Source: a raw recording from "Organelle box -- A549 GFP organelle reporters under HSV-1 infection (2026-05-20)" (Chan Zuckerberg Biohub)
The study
Live A549 human lung adenocarcinoma cells, each well carrying one of eight GFP-tagged organelle markers, were filmed uninfected or with mCherry-tagged herpes simplex virus 1 (HSV-1) at MOI 3, on a spinning-disk confocal.

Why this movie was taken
It is one field of many in a collection of organelle reporters under infection, not chosen for what it shows. This is infected well C5 (16 fields with this marker); uninfected well D5 (9 fields) is the control. Fields of a well may overlap and are not independent replicates. Top left: GFP-RAB11A, a recycling endosome marker, as a maximum projection that may not span the full cell depth. Top right: label-free phase reconstructed from brightfield, one plane. Bottom left: the virus's mCherry, which fills infected cells, one plane. Bottom right: Hoechst (DNA), one plane. Eight frames, at 0, 3, 6, 9, 12, 15, 18 and 21 h after virus was added; 0.349 µm per pixel. Cells can move, divide or detach unseen between frames. Fluorescence has fixed contrast and gamma 0.7; the brightest parts can saturate. Bleaching, drift and focus are uncorrected.

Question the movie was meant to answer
Do RAB11A distribution, cell shape, nuclei and viral mCherry change over 21 h after virus addition, and if so, when and in which cells?

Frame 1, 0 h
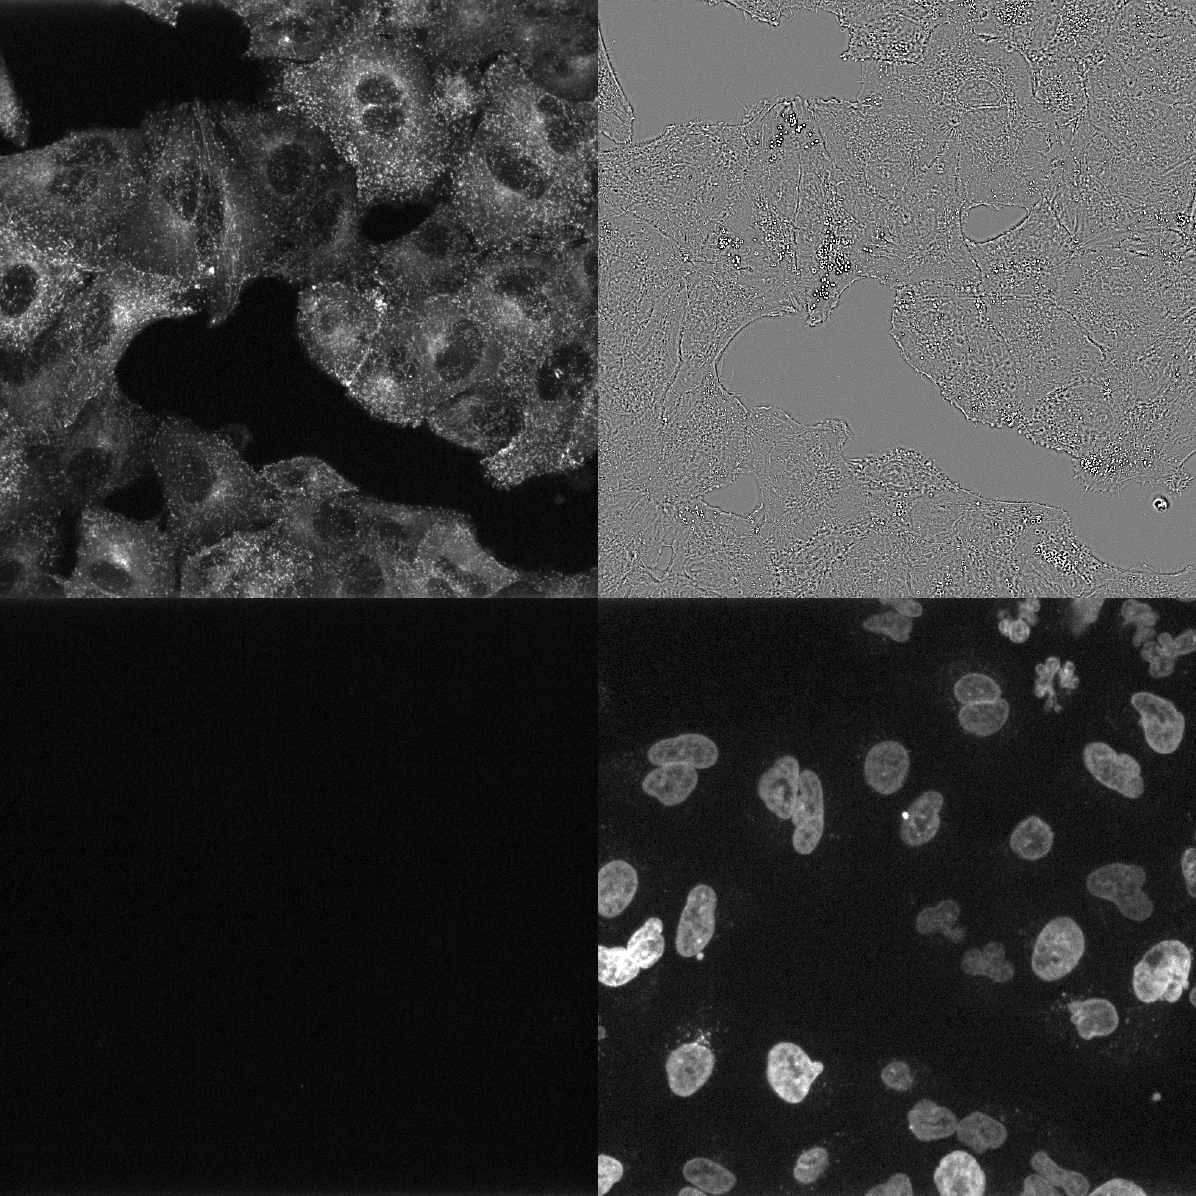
These A549 cells are a flat, adherent epithelial sheet with open gaps, and they are running ordinary membrane recycling. RAB11A is a small GTPase that carries internalised receptors and membrane from the recycling compartment, typically gathered near the centrosome, back to the plasma membrane along microtubules and actin. GFP-RAB11A fits that here: fine puncta spread to the cell margins, many cells also have a brighter cluster beside the nucleus, and nuclei are largely excluded. Reporter level differs widely between neighbours, so each cell is best compared with itself.

HSV-1 must deliver its genome to the nucleus, express genes in sequence, replicate its DNA there, and finally wrap capsids in cytoplasmic membrane. Work in other cells implicates RAB11-positive endocytic membranes in that wrapping, so the experiment asks whether infection reorganises this compartment.

At 0 h no cell shows mCherry above background, as expected before viral gene expression; this cannot tell which cells have taken up virus. Most nuclei are smooth ovals with textured chromatin, but several are already deeply lobed or fragmented-looking, and some cells appear binucleate, such as the one with paired nuclei near the top. Those irregularities predate detectable viral expression, so they are baseline and not evidence of infection.

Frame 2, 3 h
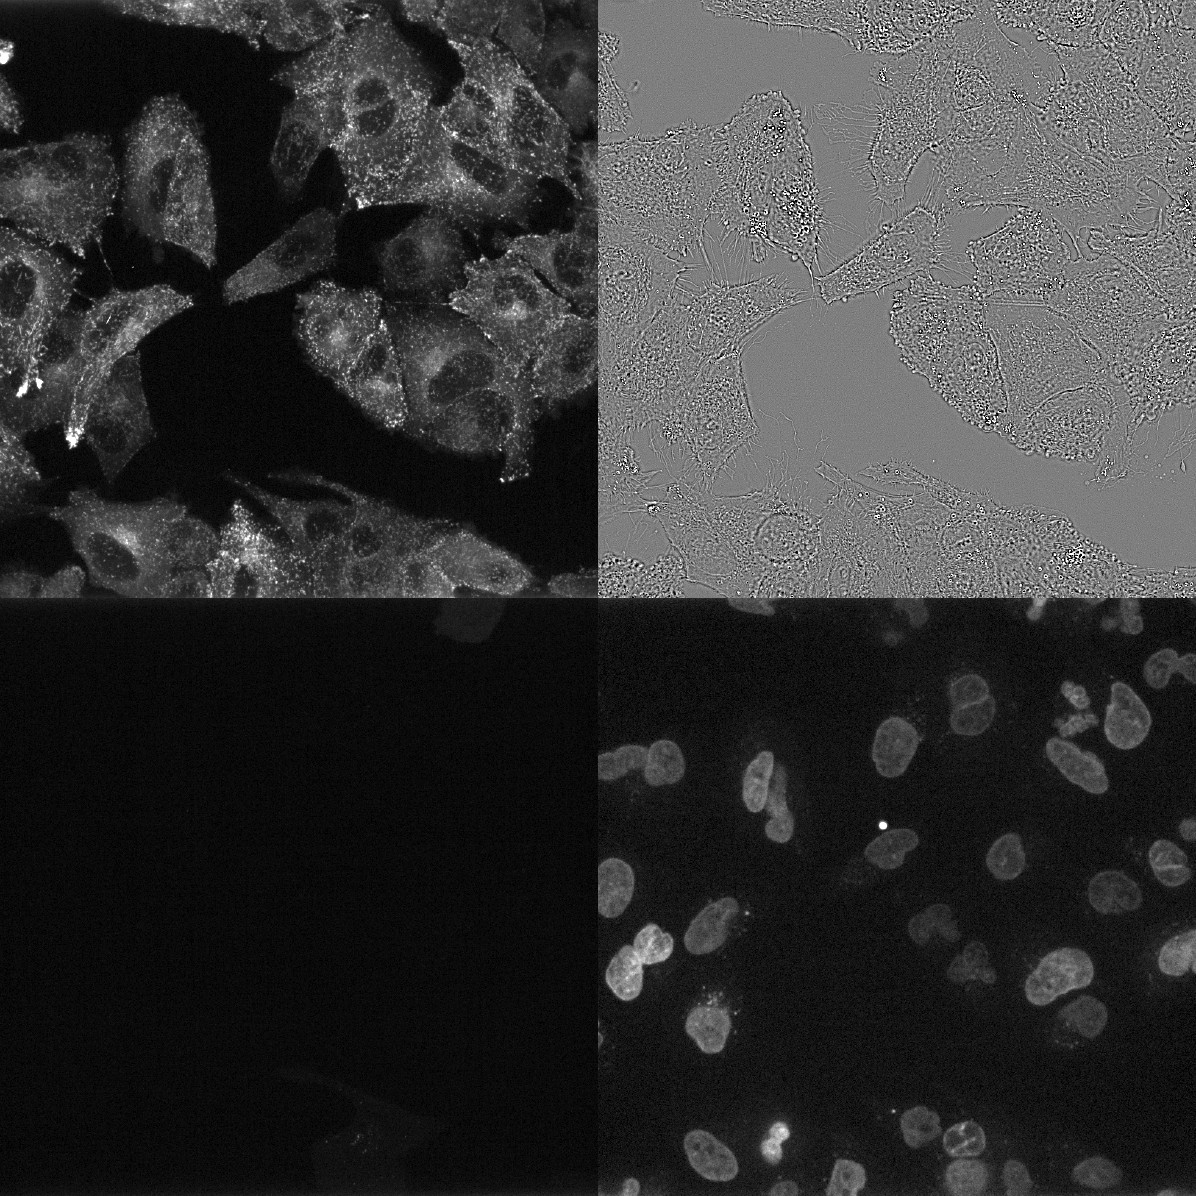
The sheet is loosening: many A549 cells have pulled in their margins and partly lost contact with neighbours. The area they cover has fallen by about a fifth, several cells stand nearly alone, and fine threads fringe the edges in phase, most likely retraction fibres left where adhesions held as the cell body withdrew. GFP-RAB11A follows this change of shape, with bright accumulations at some tapered tips, notably in cells on the left. Recycling membrane may be gathering there, though thin membrane folded into a retracting tip would look similar.

Viral gene expression is just becoming detectable, as faint mCherry in one cell at the top edge and one in the lower group, which has a thin process reaching into the gap. Retraction is far more widespread than mCherry. Cells in the uninfected well spread over the same 3 h, so this is probably an early response to virus in cells not yet reporting, although a handling difference between wells cannot be excluded.

The lower-group reporter already has mCherry specks over one nucleus, whose DNA is drawn into a rim and septa, while the nucleus beside it stays even. That fits early replication compartments displacing chromatin. Hoechst is dimmer elsewhere without such a pattern. One rounded mCherry-silent cell holds two compact bright chromatin masses, from division or death.

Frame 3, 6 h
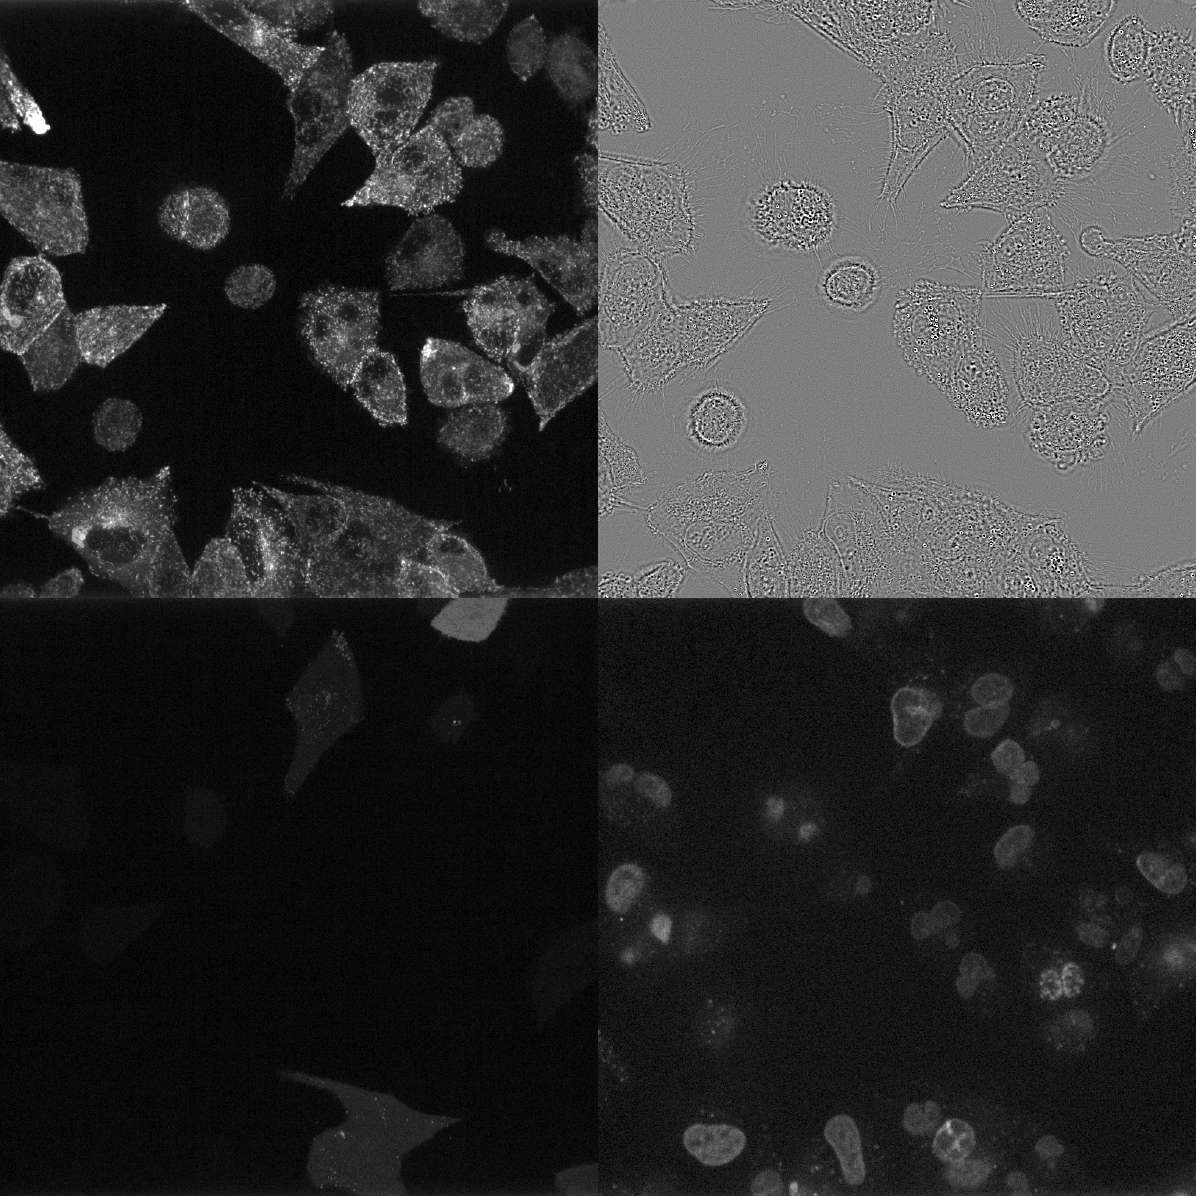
Rounding has overtaken simple retraction: A549 cells are releasing adhesions and contracting, probably as actomyosin tension pulls them off the substrate, and they now cover little more than half their starting area. Cells bordering the central gap that were elongated at 3 h are now discs ringed by fine threads. Mitosis also rounds cells, but no clear metaphase plate shows; the discs' Hoechst is weak and blurred, probably partly because the nuclei have risen out of the plane.

Viral expression has risen strongly in the top-edge and lower-group cells. The tapered upper cell and a small cell near it now report too, both already with mCherry puncta, and the left group and a right-edge cell are just above background. Shape and mCherry do not match one to one: the brightest cells stay spread, while two discs show no clear signal. The largest disc looks like two apposed cells, with faint mCherry on one side only. The tapered cell's nucleus has changed from evenly stained at 3 h to rimmed and folded as reporting began, consistent with chromatin displacement.

GFP-RAB11A puncta are more evenly scattered in many contracted cells, though thicker cells project differently. One lower-left cell, still mCherry-silent, has swollen bright bodies beside its nucleus where it had a perinuclear cluster before.

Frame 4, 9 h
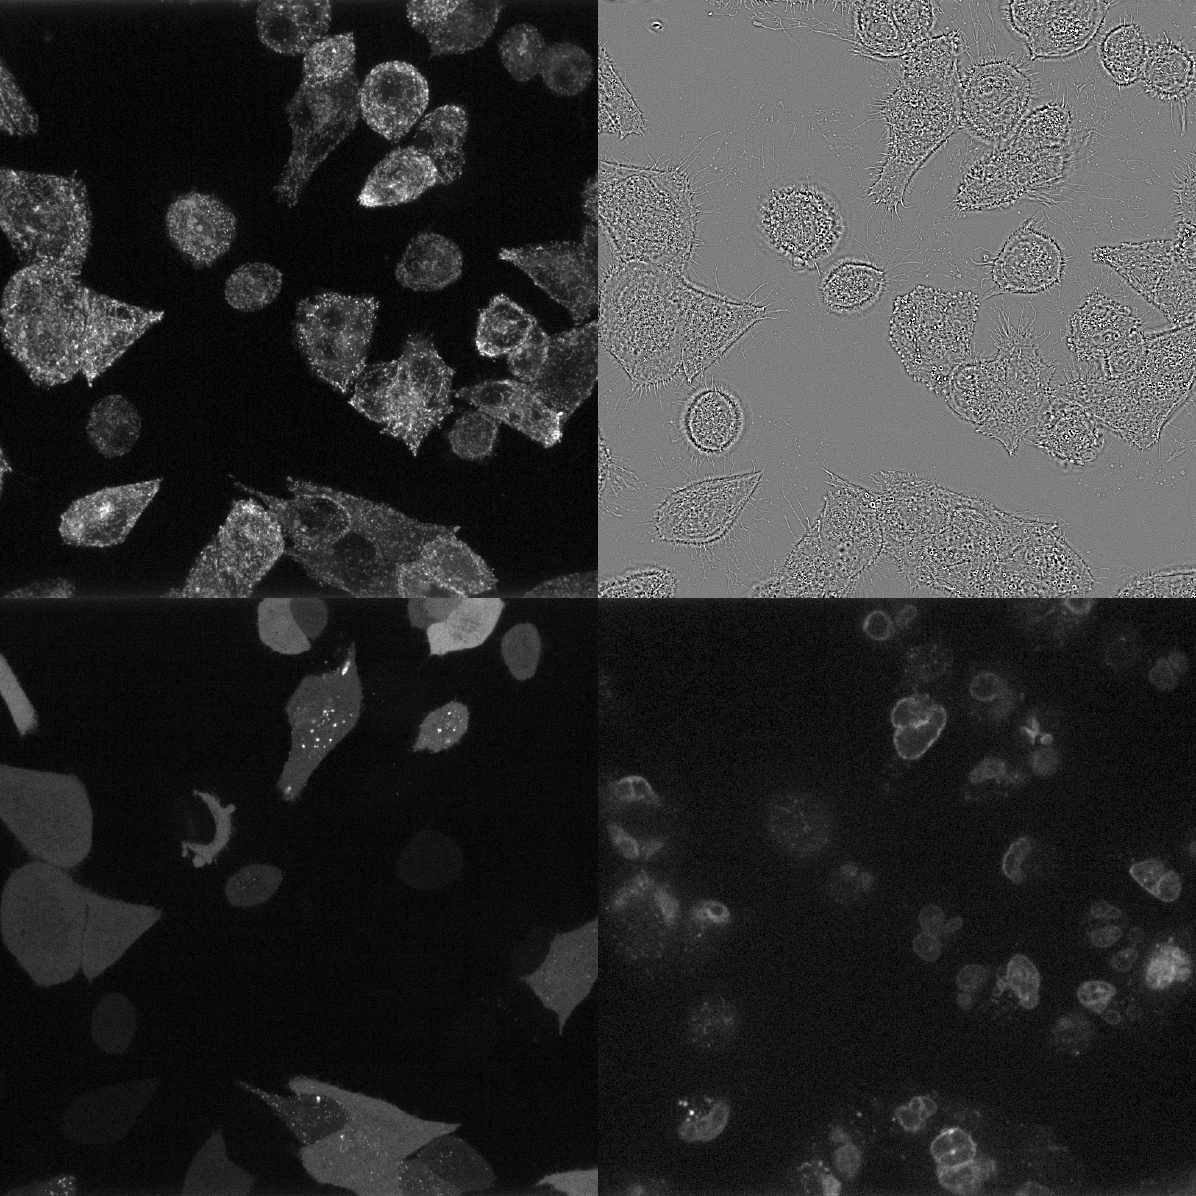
Viral gene expression has become widespread in the A549 cells: mCherry now fills the spread group on the left, several top-edge cells and most of the lower group, and is faint in some discs. Onset is staggered, as expected when cells start infection with different virus doses or cell states. In the tapered cell and its smaller neighbour the mCherry puncta have coarsened into bright foci, perhaps by aggregation or lysosomal accumulation.

In the left group, two cells divided by a sharp border at 6 h, only one of them faintly reporting, now appear as a single body with even mCherry. Cell fusion is the likely reading, although one cell could have slid over the other.

The two-part disc shows mCherry only as a ragged crescent, supporting a reporting cell against a near-silent partner. Rounding continues, but one newly rounded upper cell is barely above background while the much brighter left cells stay spread, so rounding does not track mCherry level.

Hoechst now outlines the rim of more nuclei, including the teardrop cell's, which has only begun to report. Growing replication compartments can push chromatin outward like this.

GFP-RAB11A is dispersed in the left reporters, while a silent central cell keeps a dense cluster. The lower-left cell with swollen bodies has contracted, now reports faintly, and retains a cluster: dispersal is not uniform.

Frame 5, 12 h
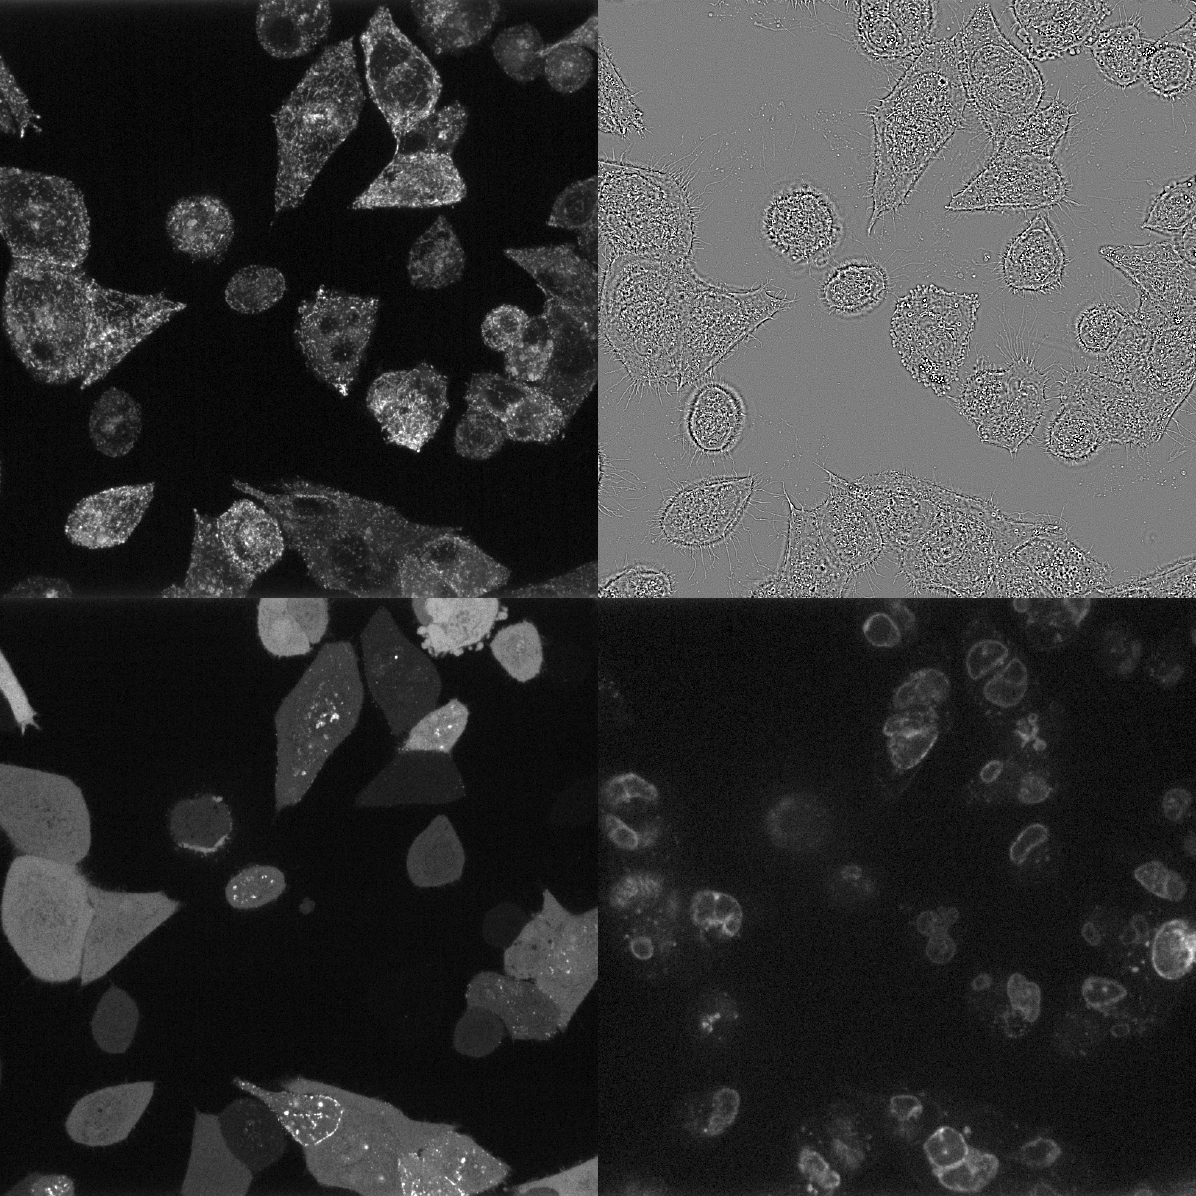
Viral gene expression has now spread to most of the A549 cells and intensified in many earlier reporters. The two large central cell bodies have separated from each other but remain mCherry-silent, and one still has dense RAB11A.

The tapered reporter has probably fused with the RAB11A-bright, nearly mCherry-silent cell that capped it at 9 h. The border between them has gone, mCherry and GFP now run at similar levels through the whole enlarged body, and a second nucleus lies inside it. Viral glycoproteins on an infected cell's surface can drive such fusion, but it is rare in HSV-1 infection [PMC5962101].

Shape change is partly reversible: the rounded upper cell has re-spread, with two apposed nuclei in plane and faint mCherry. The two-part disc's dark partner now reports, and the bright crescent has thinned to a rim. A bright top-edge cell is blebbing, probably because cortical contraction is pushing out weakly attached membrane; early death is possible.

mCherry foci have clumped in the fused tapered cell where GFP-RAB11A is also concentrated. Virus-protein-bearing membranes may be meeting recycling endosomes, but lysosomal material or bleed-through could produce the same overlap. In the lower group, mCherry traces a rounded outline, either a nuclear rim or a cell border. Hoechst-rimmed nuclei are clearer, including one in the left group.

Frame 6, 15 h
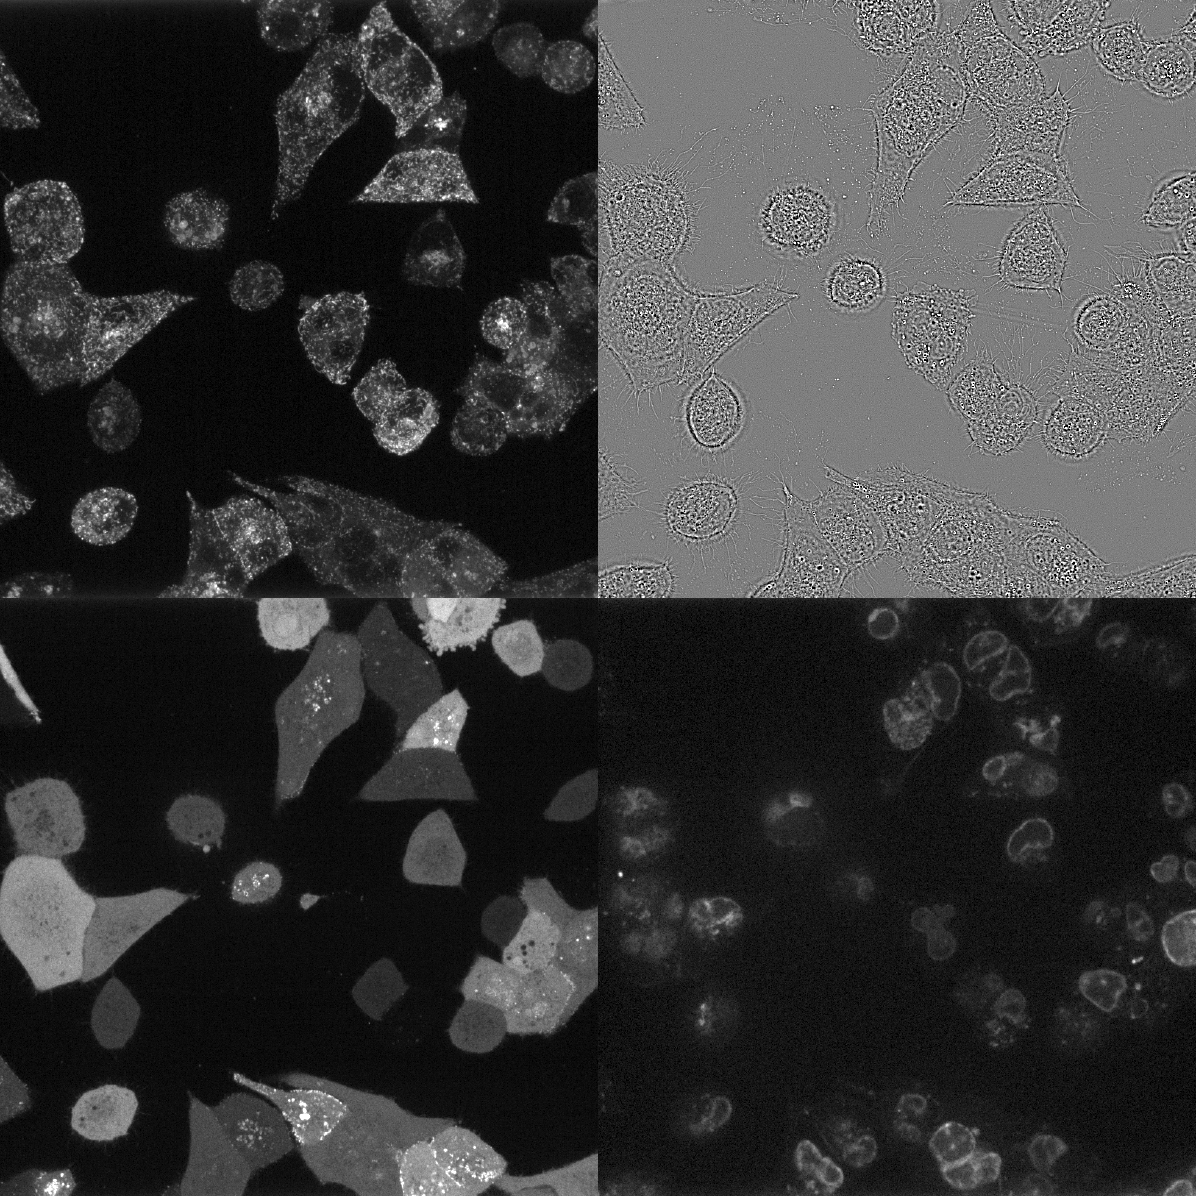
Viral expression keeps recruiting late A549 cells: a disc near the top right, a cell on the right edge and one lobe of the lower central pair now report mCherry. The other lobe and the neighbouring central cell stay silent. Adhesion loss is still staggered, with the upper left-group cell and the tapered lower-left cell rounding only now, hours after they began reporting. Round voids exclude mCherry in several cells, probably swollen vacuoles or lipid droplets.

GFP-RAB11A gathers again beside the nucleus in the teardrop cell, the lower left-group cell and the mCherry-focus-bearing upper cells, so the earlier dispersal was not lasting. Recycling membrane may be returning to a centrosomal or viral assembly site. Bleed-through is a weaker explanation for the overlap: the lower group's brightest mCherry foci lack matching GFP, while the left cell clusters RAB11A without foci.

The lower group's rounded mCherry outline now encloses a filled, tailed shape, favouring a cell border over a nuclear rim. The blebbing cell persists, arguing against rapid lysis.

